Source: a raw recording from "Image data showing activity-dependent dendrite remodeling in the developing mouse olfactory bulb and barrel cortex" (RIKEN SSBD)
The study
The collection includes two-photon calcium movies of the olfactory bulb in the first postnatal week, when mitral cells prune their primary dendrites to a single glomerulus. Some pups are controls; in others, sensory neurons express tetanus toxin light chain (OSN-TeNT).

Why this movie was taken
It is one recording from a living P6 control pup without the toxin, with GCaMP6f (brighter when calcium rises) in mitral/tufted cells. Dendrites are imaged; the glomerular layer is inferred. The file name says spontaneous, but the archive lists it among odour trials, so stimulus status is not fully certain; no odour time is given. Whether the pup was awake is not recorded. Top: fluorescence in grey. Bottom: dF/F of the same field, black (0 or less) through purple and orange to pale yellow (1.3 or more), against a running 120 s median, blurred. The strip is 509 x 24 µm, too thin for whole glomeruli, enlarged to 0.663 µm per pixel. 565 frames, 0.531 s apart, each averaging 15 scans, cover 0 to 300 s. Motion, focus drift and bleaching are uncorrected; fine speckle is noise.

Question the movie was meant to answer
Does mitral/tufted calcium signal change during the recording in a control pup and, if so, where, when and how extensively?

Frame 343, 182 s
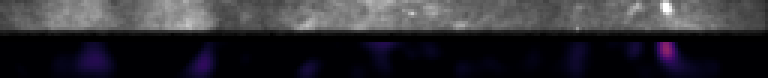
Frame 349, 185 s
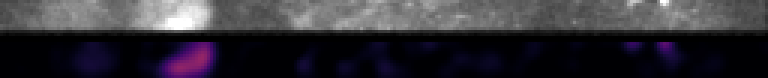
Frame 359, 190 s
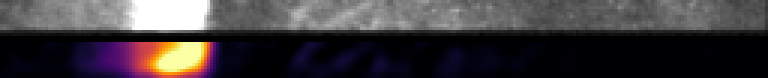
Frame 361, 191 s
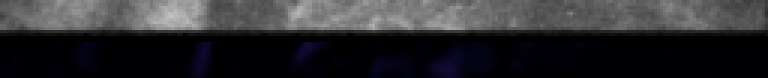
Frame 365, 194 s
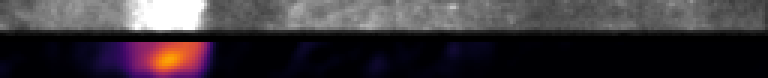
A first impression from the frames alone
The glomerulus-like hotspot slides into the strip as tissue drifts, so part of the 'largest burst cluster' may be better sampling of its core. Seen: at 0, 60, 119, 144 and 145 s the strongest dF/F touches one long edge of the strip. At 188-197 s the hotspot lies in the middle or toward the opposite edge, and by 230, 240 and 248 s it is back at the first edge. Over the same period the sharp border shifts about 8 µm along the strip. Bright objects enter from the first edge while the compact structure leaves at the opposite one. One rigid, reversible shift would explain all of this. Inference: the centre of the active glomerulus usually lies just outside the strip, and drift brought it in. Because the 120 s median still reflected the earlier position, brighter tissue over formerly dimmer pixels would also inflate dF/F. The cluster of bursts is real, since it returns to baseline between peaks, but its large amplitudes may be partly geometric. The saturated burst near 143 s came before the obvious drift, so drift cannot explain every large event. The notes treat hotspot shifts as changing tuft recruitment and do not link them to the drift.

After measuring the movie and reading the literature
Tissue drift moves an active glomerulus-like patch
In one recording, the whole tissue drifted by nearly the height of the imaged strip and the bright patch moved with it, but drift explains only a small part of the size of the three strongest flashes in the late cluster.

Two tests this claim needs could not be run: a taller field or z-stack, and raw data without clipping. A third, fitting the strongest bursts themselves, came out mostly against: 3 of 4 saturated bursts do not fit the tissue shift.

In this P6 control pup one glomerulus-like patch of mitral/tufted dendrites flashes repeatedly. The first reader proposed that drift moves its hottest point and inflates the largest burst cluster. The first part holds for this movie; the second holds weakly.

Seen: the preparation is still until about 153 s, then shifts smoothly by about 18 µm across and 9 µm along the strip at 180 s, partly returns, and makes a smaller excursion near 262 s. The peak value depends on chaining, but separate regions and a fixed reference agree wherever overlap allows. The patch border and bright objects move too. In 17 of 17 unsaturated bursts with a shift of at least 2.5 px the patch moved towards the tissue's position, 14 of 17 within 1.5 px; in the second excursion 7 of 7 were within 1.5 px. Slopes are 1.13 along and 0.77 across, so the match across is imperfect; at 202-255 s only 8 of 14 bursts are nearer tissue shift than zero.

Effect on amplitude: centring the patch adds roughly 7%. Compared with the no-drift ratio of 0.91, the stale baseline inflates the cluster by about 10% overall and 19% at 193-202 s, but not at 184-192 s. After correction 4 of 10 cluster bursts exceed the largest of 28 bursts before 140 s, and 3 of 10 still do after a 27% trim; the other 6 are ordinary. A local-median baseline leaves only the 184 s burst clearly larger. The 142 s burst reached 1.50 without displacement.

Could processing have produced it? The strip excerpt and moving baseline produce the apparent hotspot shift and part of the later amplitudes. Averaging 15 scans and blurring cannot create on-off flashes; in 13 of 13 listed bursts displacement within the frame was about 0.2 px or less. Clipping makes four large events lower bounds. Signal was rebuilt from display colours. A focus change is plausible and unmeasured.

Untested: what moved the tissue, whether the patch is one glomerulus, and whether movement and activity are linked. Other movies cannot test this, 0 of 2 having a comparable excursion. Motion confounds are known (nearest opened, PMC5559509), as is glomerulus-specific activity after P3. The probable source paper could not be read. What remains is a caution about this file: its hotspot position must not be read as recruitment.

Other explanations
1. Changing tuft recruitment moved the hotspot. For: slope across is 0.77 rather than 1, 3 of 4 saturated bursts misfit, 8 of 31 maps fit better unshifted. The 7 px search limit and clipping explain part of this. Against: 17 of 17 at large shift and the co-moving border. About 8% as main cause; minor recruitment changes, especially in the largest bursts, are not excluded.
2. Amplitude is mainly core sampling plus stale baseline. For: ~7% core gain and ~10% relative inflation overall, ~19% at 193-202 s. Against: 3 of 10 bursts survive a 27% trim, and 142 s reached 1.50 at -0.17 px shift. About 10%.
3. Jolts produce the flashes. Against: in 13 of 13 listed bursts single-frame displacement is at most 0.19 px across and 0.22 px along. Mid and right patches change at most 7.7% and 2.6%; the left rises 26% at 142 s and 11% at 184 s, so wider activation or scattered light is possible. About 2%.
4. Added focus change alters gain. For: 2 of 2 outbound/return comparisons at near-matched shift correlate 0.81 and 0.76 against 0.87 for neighbouring times and 0.92 at rest (2-5 quiet frames each). Plausible as a contribution (~45%), and its effect on amplitude is unmeasured.
5. Baseline choice. With 10th- or 25th-percentile baselines 184, 190 and 192 s stay at 1.13-1.49; with a local median, itself raised by dense bursts, 190 and 192 s fall to 0.78 and 0.66, near the earlier maximum of 0.71, and only 184 s (1.36) stays clearly larger.

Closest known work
Nearest: PMC5559509 (opened): slow drift shifts the z-score and motion events may be mistaken for neuronal activity unless registered. Same kind of artefact; differs in adult auditory cortex and whole cells rather than a truncated patch.
PMC7318612 (opened): z-motion of several µm alters fluorescence of small structures and changes the apparent correlation of activity with running; axial, adult visual cortex.
PMC11873734 (opened): Imai review; spontaneous glomerulus-specific mitral activity from P3; nothing on drift or thin-strip sampling.
PMC10644373 (opened): same group, pruning; no matching calcium measurement in passages read.
PMC12121936 (not opened; abstract only): toolbox listing movement artefacts.
Left as new: only the diagnosis and size of the drift in this one file.

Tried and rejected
Fixed-reference registration limited to 6 px hit its ceiling at 169-187 s and the left patch was unstable there; replaced by a chained mosaic. Saturated bursts were excluded from fits (4 of 75; 3 of 4 disagree with tissue shift). The cross-strip slope of 1.03 in my first submission was an axis error, withdrawn. The statement "no overall inflation" was also withdrawn, because the no-drift ratio is 0.91, not 1. Identical-tissue amplitude could not be measured above 5.2 px shift, including 184 s. First amplitude script failed and was rerun. Consecutive frames are not exact duplicates in this decode and lag-1 noise correlation is 0.066.

